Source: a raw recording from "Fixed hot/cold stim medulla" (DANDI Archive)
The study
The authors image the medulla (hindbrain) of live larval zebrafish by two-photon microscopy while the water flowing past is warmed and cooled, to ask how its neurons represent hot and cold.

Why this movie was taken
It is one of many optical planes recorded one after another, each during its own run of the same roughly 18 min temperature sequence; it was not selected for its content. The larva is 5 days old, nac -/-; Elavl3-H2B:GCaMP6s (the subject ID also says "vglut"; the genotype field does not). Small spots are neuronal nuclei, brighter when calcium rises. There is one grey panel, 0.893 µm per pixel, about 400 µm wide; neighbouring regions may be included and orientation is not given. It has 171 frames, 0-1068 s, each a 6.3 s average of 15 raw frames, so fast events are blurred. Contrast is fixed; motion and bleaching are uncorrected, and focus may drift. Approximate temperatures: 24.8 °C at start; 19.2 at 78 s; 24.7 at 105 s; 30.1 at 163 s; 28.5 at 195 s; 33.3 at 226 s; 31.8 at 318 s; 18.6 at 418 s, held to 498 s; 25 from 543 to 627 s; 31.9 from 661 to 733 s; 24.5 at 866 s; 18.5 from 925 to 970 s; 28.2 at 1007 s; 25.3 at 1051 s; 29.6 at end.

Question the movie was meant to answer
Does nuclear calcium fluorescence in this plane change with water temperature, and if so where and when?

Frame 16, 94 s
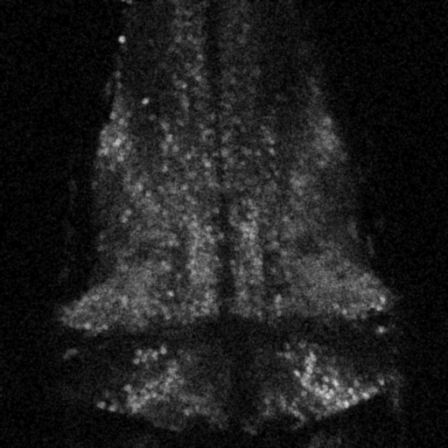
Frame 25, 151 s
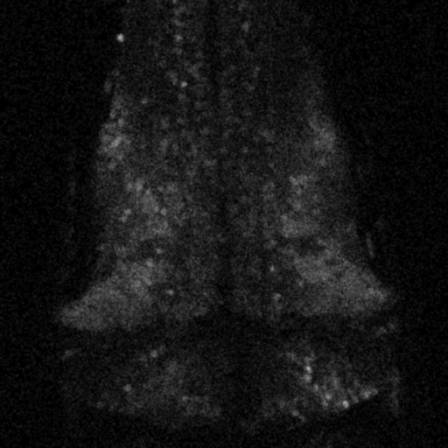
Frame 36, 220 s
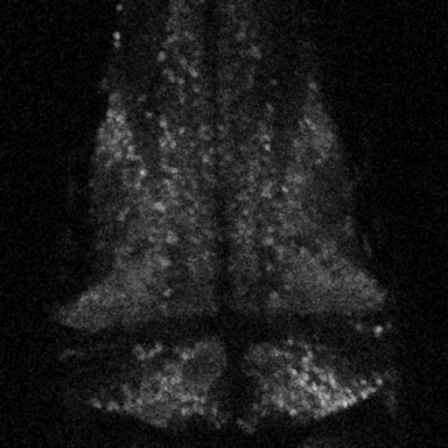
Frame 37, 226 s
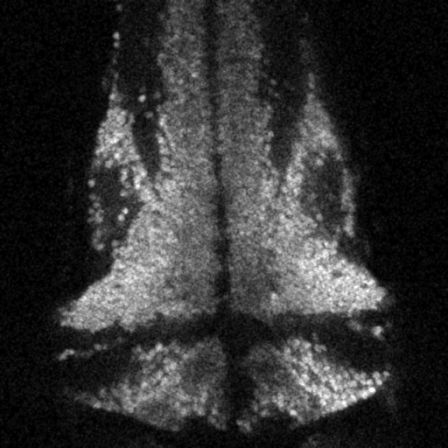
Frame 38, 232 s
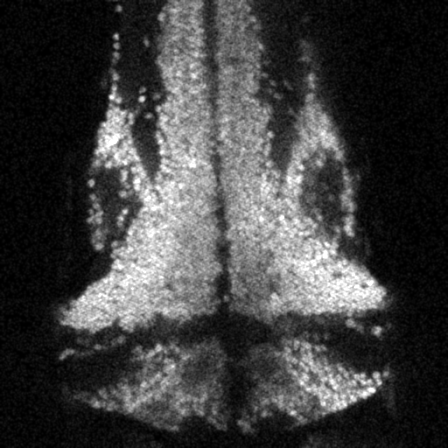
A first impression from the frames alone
Heat is followed twice by a stepwise mass calcium event with the same order on both sides of the brain. Seen: the groups beyond the gap brighten first (from about 201 s). The wide end jumps at 226 s and the caudal columns at 232 s. The order repeats at 685, 691 and 697 s. At 691 s the lateral wide end is bright while tissue near the midline and the caudal columns is still dim, so recruitment also appears to run from lateral to medial. Left and right advance together across the cell-poor midline. Known: spreading depolarization moves at millimetres per minute, whereas seizures and arousal use synapses and can be bilateral at once. Inference: near-simultaneous recruitment of the two sides suits a shared trigger (commissural seizure, neuromodulatory arousal, or brain-wide metabolic stress in warm water) better than one wave from a single focus. The near-total recruitment and minutes-long plateau still allow depolarization. A 6 s average cannot resolve a front.

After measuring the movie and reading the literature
Warm water repeatedly triggers hindbrain calcium surges, one wave-like
In one young zebrafish in warm water, nearly every hindbrain neuron in view surged in calcium suddenly and reversibly, six times across three recordings; in one of the six the surge clearly travelled along the brain at about 1.5 mm per minute, but what caused it was not tested.

Untested first: nothing here measures membrane potential, potassium, oxygen, heartbeat or field activity, so the mechanism is inference, and all mass events come from one fish.

What is seen is strong. In plane 8 of fish 76, 361 of 363 nuclei brighten more than 1.5-fold in each of two surges, median about 6-fold, within two frames. The background is unchanged and drift small. Planes 6 and 9 show two such surges each, making six in six hot periods. Plane 3 shows none. Fish 90 shows a milder heat response: 40-62% of nuclei pass 1.5-fold but only 4-12% pass 3-fold. Signal in planes 6 and 8 returns to baseline between and after surges.

The reported order is real within plane 8: lateral wide-end tissue leads, midline and caudal columns trail, left and right together (rho 0.84). Two parts need narrowing. The groups beyond the gap first make a small separate warming response; their mass jump falls in the same frame as the hindbrain's. And the order is not fixed: wide end before caudal end holds in 4 of 6 surges, is ambiguous in one and reverses in one. One surge, in plane 6, began just after cooling had started.

The reversed surge, plane 9's second, is a travelling front: 1.5-1.6 mm/min on both sides. Frame averaging cannot have made it, because the caudal end is already fading in the frame where the wide end peaks. That speed matches spreading depolarization in mice and locusts. But it is 1 of 6. The other five have no demonstrated slow front, apparent speeds from 1.6 to 16 mm/min, and poor fits. The clear front also faded within a frame and re-rose, there was no swelling, and silence afterwards was not shown. Four surges run in what is probably the front-to-back direction published for drug seizures.

I put a reversible spreading-depolarization-like event at about 50% and a generalised seizure at about 30%; one could start the other. The first reader's argument from bilateral timing is weak, since plane 9's slow front is itself bilateral. Earlier onsets in later planes suggest a preparation growing more fragile.

The nearest opened paper reports a hindbrain-first calcium wave after cardiac arrest in larvae. What is left as new is the warm-water setting, the reversal and recurrence, and one mapped front. The source paper was not found and the key warming study could not be opened, so I call it a new case of a known kind.

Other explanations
1. Generalised seizure or ictal recruitment (about 30%). For: 4 of 6 events run from wide end to caudal end, 3 at 4.6-16 mm/min apparent speed or faster in truth; bilateral; the fade and re-rise in plane 9 could be two discharges. Rapid front-to-back order is the published pattern for drug seizures, and the wide end is probably rostral (inference from anatomy). Against: plane 9's slow reversed front; minutes-long smooth plateau.

2. Failing or oxygen-short preparation as the underlying cause (about 50%; overlaps the best explanation and rival 1). For: 1 of 2 fish, absent in plane 3, earlier onset in later planes. Against simple death: signal returns to baseline after each plane 8 and plane 6 event. Oxygen and heartbeat unmeasured.

3. Heat-evoked arousal or neuromodulation (about 10%). For: fish 90 shows a milder heat response in 40-62% of nuclei, so a graded extreme of a normal heat response is not excluded. Against: medians 4-7x with 96-99% recruited, slow front.

4. Imaging artefact: gain, focus, temperature effect on GCaMP (under 5%). Against: flat background, no such step in plane 3 under the same stimulus.

5. One trigger with a fixed anatomical order, the first reader's reading (about 10%). For: rho 0.84 within plane 8 and 0.82 within plane 6. Against: rho -0.52 between plane 8 event 1 and plane 9 event 2, and -0.08 within plane 9.

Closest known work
Nearest opened: PMC5583756 (passages). Larval HuC:GCaMP5 zebrafish; cardiac arrest gives a calcium wave from hindbrain to midbrain and telencephalon in 15 of 26 fish, latency about 1801 s, then calcium overload. Same: mass wave with sustained calcium. Left as new: trigger is warm water of about 31-33 C rather than arrest; the events reverse and recur; one front is mapped.

PMC9522358 (NOT openable): Andreassen 2022, warming, oxygen and brain dysfunction in larval zebrafish. Through PMC12308358 (opened, passages): calcium peaks in medulla and tectum decline before the thermal limit, and oxygen matters. Whether it also reports brain-wide depolarization is an untested memory; if so, little is left as new.

PMC6424556 (opened, passages): PTZ seizures, all regions, rapid anterior-to-posterior order; drug-induced, no heat.

PMC10445687 (opened, passages): one hyperthermic seizure raises later spreading depolarization in Scn1a-deficient mice, 2.2 mm/min; no SD in wild type there.

PMC5579280 (opened, passages): cold-induced spreading depolarization in locust, about 1.8 mm/min.

PMC11471146 (opened, passages) and PMC11214424 (opened, passages): only cite Andreassen 2022.

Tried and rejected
- Gain step, saturation, focus jump: not supported.
- Averaging as the source of the front: each frame averages 15 raw frames (6.3 s), so it blurs sub-frame timing, and the 2-3 s lags in planes 6 and 8 depend on assuming similar rise shapes. It cannot create plane 9's front: caudal tissue stands at about 0.74 while the wide end is near 0 in frame 107, and caudal tissue is already falling (about 0.7) while the wide end reaches 1.0 in frame 109. The smoothing (4-5 px) is far smaller than the front's travel. Fixed contrast and absent motion correction do not explain it.
- Swelling test: uninformative.
- Post-event quiescence: not shown. Plane 6 residual rose from 5.5 to 9.4 x1e-4 at 335-410 s; later zeros may reflect smooth decay.
- Plane 9 re-rise fit (0.5-0.6 mm/min): 30 blocks a side and incomplete recovery, not used.
- Bright-image nucleus selection replaced by whole-movie-mean selection.

